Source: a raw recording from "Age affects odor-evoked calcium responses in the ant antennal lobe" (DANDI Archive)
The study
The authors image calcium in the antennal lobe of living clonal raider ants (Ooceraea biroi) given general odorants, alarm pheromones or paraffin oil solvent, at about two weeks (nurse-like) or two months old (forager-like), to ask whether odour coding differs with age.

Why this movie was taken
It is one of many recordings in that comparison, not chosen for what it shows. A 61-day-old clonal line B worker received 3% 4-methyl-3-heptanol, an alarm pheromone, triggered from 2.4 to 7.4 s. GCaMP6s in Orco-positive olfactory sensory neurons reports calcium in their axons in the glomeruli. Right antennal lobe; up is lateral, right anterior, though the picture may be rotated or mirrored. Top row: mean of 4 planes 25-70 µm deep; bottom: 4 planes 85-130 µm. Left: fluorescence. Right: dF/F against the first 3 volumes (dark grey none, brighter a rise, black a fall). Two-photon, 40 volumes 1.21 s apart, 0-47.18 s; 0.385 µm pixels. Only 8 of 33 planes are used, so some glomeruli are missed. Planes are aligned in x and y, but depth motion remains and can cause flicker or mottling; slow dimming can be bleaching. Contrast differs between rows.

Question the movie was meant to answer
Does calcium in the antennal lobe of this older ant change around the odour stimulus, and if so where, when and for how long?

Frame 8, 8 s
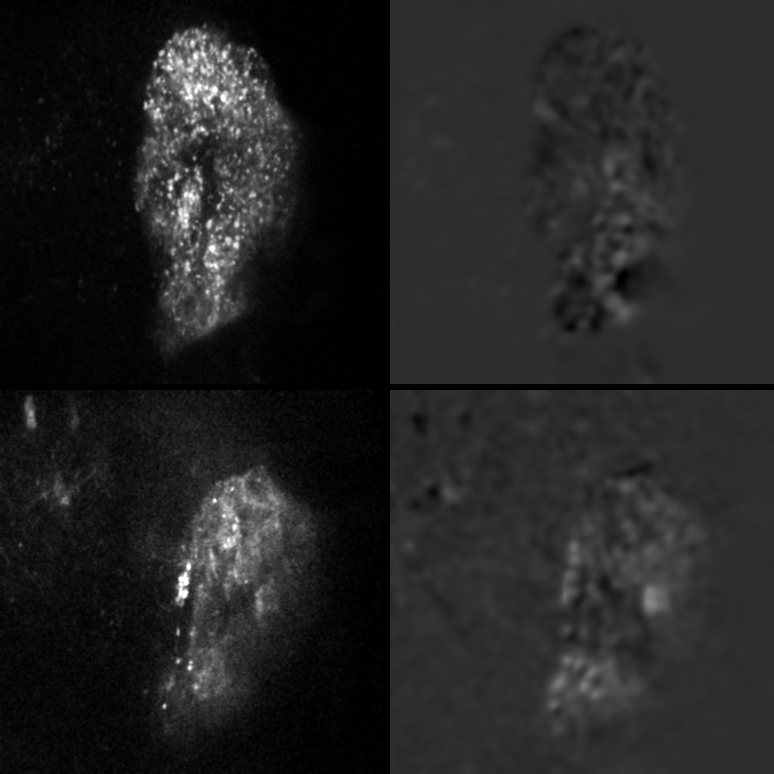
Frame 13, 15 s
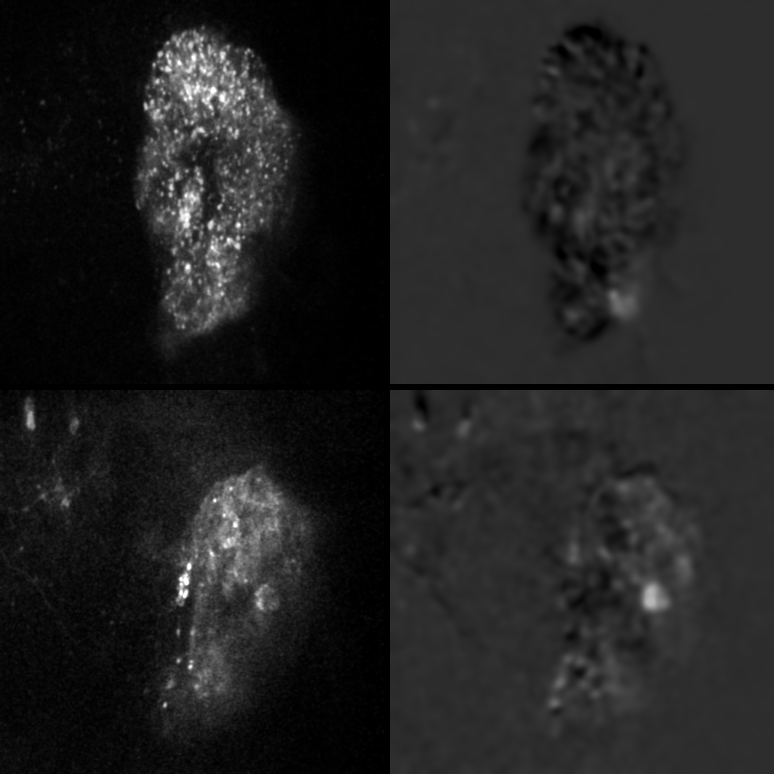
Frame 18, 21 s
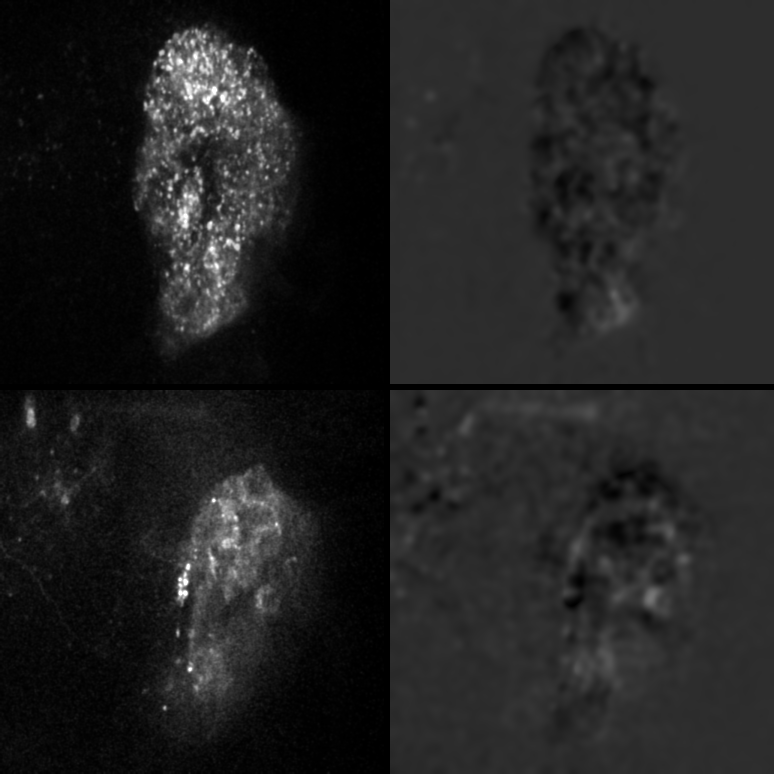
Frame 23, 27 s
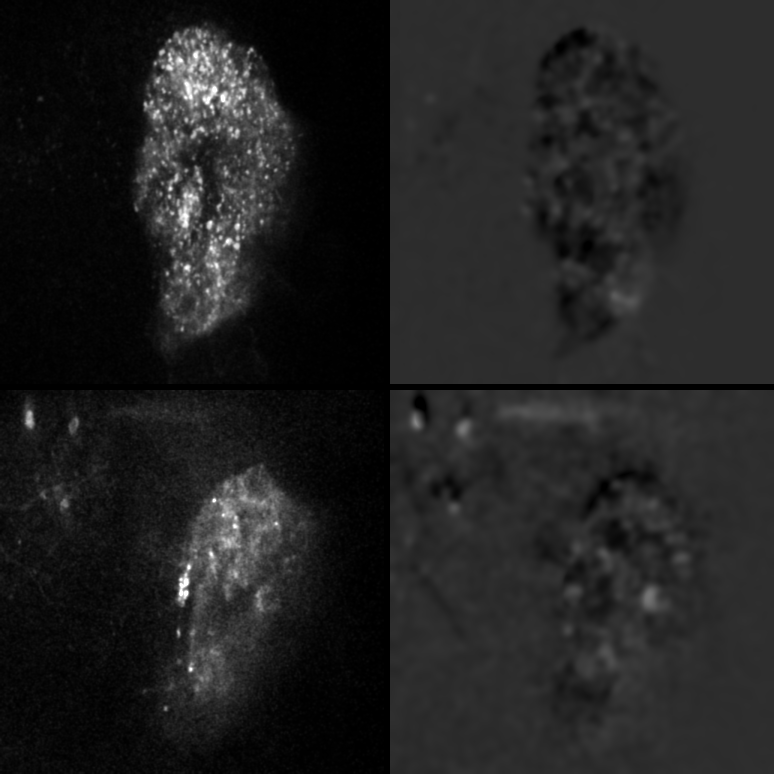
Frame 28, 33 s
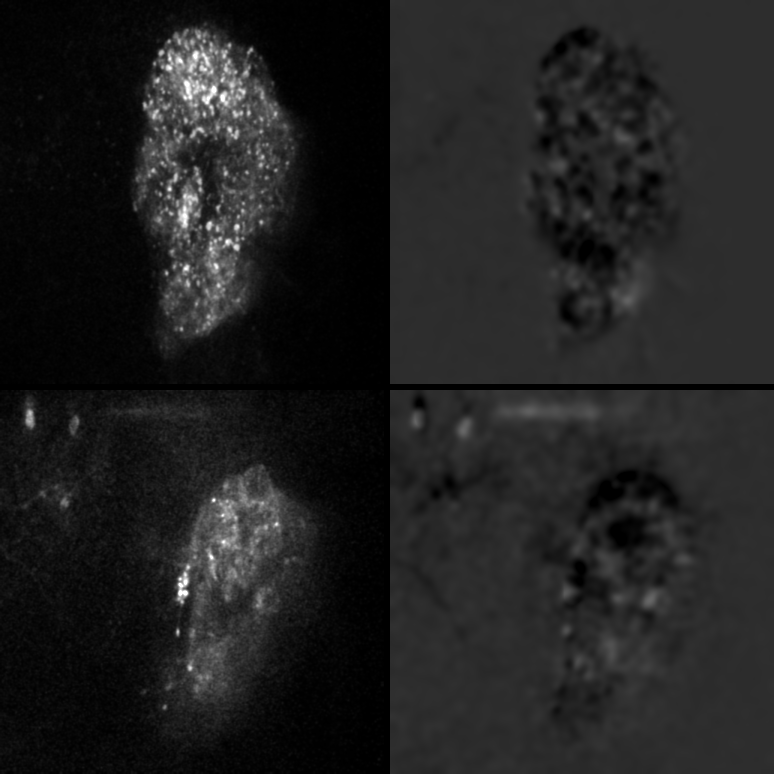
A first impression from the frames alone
One glomerulus stays raised for over 25 s, starting about 6 s after the odour trigger. Frames: a compact patch jumps to nearly 50% above baseline at 8 s, after the 2.4-7.4 s trigger. It peaks near 75% at about 15 s, surges again near 25 s, and fades by 33-35 s. Knowledge: GCaMP6s decay after one brief calcium rise would not last this long. Inference: lingering pheromone, repeated or prolonged receptor neuron firing, or altered presynaptic control. The late onset is not explained by the nominal schedule. Drift probably shapes the peaks.

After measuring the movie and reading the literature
Alarm-odour spots stay lit long after the puff
In one older ant, a five-second puff of alarm pheromone made two small odour-processing spots brighten about six seconds after the trigger and stay bright for over 20 seconds, the main one clearly in both of two trials and not with solvent, but two other ants did not show it and lingering odour could explain the long tail.

What could not be tested comes first: there is no vapour trace at the antenna, only 8 of 33 planes, one paraffin trial and two of this ant's heptanol trials. The cause of the late onset and long tail is therefore inferred.

The claim kept is narrow. In one 61-day-old ant, a deep anterior glomerulus brightens after 4-methyl-3-heptanol in 2 of 2 trials, in 0 of 1 paraffin trial, and in 0 of 2 movies of other ants. In the main movie it is near baseline for seven volumes, rises 45% in volume 8 (8.5 s), is above 15% in all 22 volumes to 34 s, and is at 3% at 35 s. A depth jump at 36 s hides the true end. A second anterior patch steps up almost together with it, so 'one glomerulus' is too few; its match in the repeat is weaker.

Could averaging of planes or motion have made it? It could shape the size: image components used as covariates cut the step to 0.17 ± 0.05, and drift alone gives statistically strong local steps in the paraffin shallow planes. It is unlikely to have made it all. The spot is 28-43% raised in the eight later frames that look most like baseline, with no sideways jump, and the surround is flat. In paraffin the ring is visible but does not rise, and an artificial 45% step there is detected.

Against my reading: in the repeat, raw brightness passes threshold lastingly only at volume 11, with volume 8 holding only in local contrast; its jump there is not exceptional for that shaky movie. The other two ants lack a comparable step anywhere in the deep planes (at most 0.19 and 0.08, against 0.29), although injected steps are detected. Depth matching between ants is uncertain.

The timing is less strange than the first reader thought. The authors treat volumes 1-5 as before typical responses, take peaks from 9-14 and state a 3 s delay in redirecting the air. Yet 3-hexanone in one young ant started at volume 5, so odour, dose, age or individual may matter. That response also decayed slowly, being 37% raised across the responding lobe at 36 s.

The nearest paper opened is the source, which reports sparse alarm responses and, in its captions, time series at 48%. Prolonged receptor-axon responses are known in Drosophila. What is left as new is the duration at 3% in one ant, not separated from lingering odour.

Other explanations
Tests needed but not possible here, first: vapour at the antenna; 3D registration over all 33 planes; more paraffin trials; the third trial of this ant.

1. Depth motion or plane averaging (four planes 15 µm apart, each aligned separately) brings a static ring into view: about 6%. For: covariates shrink the step; depth drift alone gives local steps as statistically strong elsewhere (paraffin shallow planes, +0.21, z 17.9), so z values prove nothing by themselves; the repeat moves a lot (correlations down to 0.85). Against: the spot is raised in the frames that best match baseline, no x-y jump, flat surround, and a matched rise in the repeat. No deep-plane step above 0.12 in paraffin.

2. Solvent, air-flow or mechanical response: about 4%. Against: flat in 1 of 1 paraffin trial, where an injected step was detected. For: only one trial.

3. Spontaneous activity: about 2%. Against: 2 of 2 trials, none in paraffin.

4. Cause of the tail, given that the rise is real: prolonged firing or altered presynaptic control rather than lingering vapour, about 30%. For: post-stimulus responses exist in Drosophila receptor axons. Against: nothing separates it from slow clearance, and 3-hexanone in a young ant decays slowly too. Sensor decay after one brief event is too short to make the plateau alone (established knowledge).

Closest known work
PMC11265976 (opened, passages): nearest. Same dataset, odour, sensor and sparse glomerular responses, with time series at 48%. Left as new: only the length of the response at 3% in one ant, which the passages read do not discuss.
PMC5960692 (opened, passages): Drosophila receptor axons show 'prolonged' and 'off' calcium responses after 10 s stimuli. Same phenomenon; species, odours and sensor differ.
PMC11449909 (abstract in search result only, not opened): moth and fly pheromone neurons encode stimulus duration with sharply controlled pulses; differs in method.
Hart et al. 2023 on 90-day-old ants (reference 18 of the source): known here only through the source; not found in searches, and a PMC id tried from memory was not in the open collection.

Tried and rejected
Four image components as covariates reduced the step to 0.17 ± 0.05; one is collinear with the step, so not decisive. z scores were dropped as evidence because drift gives z 17.9 in paraffin shallow planes. A first paraffin scan chose a place off the ring and gave a small slow rise. The repeat's shallow medial spot is dominated by motion. My first report called the other ants weak negatives because they are dim; an injected +45% step is detected in both (0.30 and 0.27), so they are real negatives in these planes, though depth and identity matching between ants is uncertain. One script failed on a library argument and was rerun.

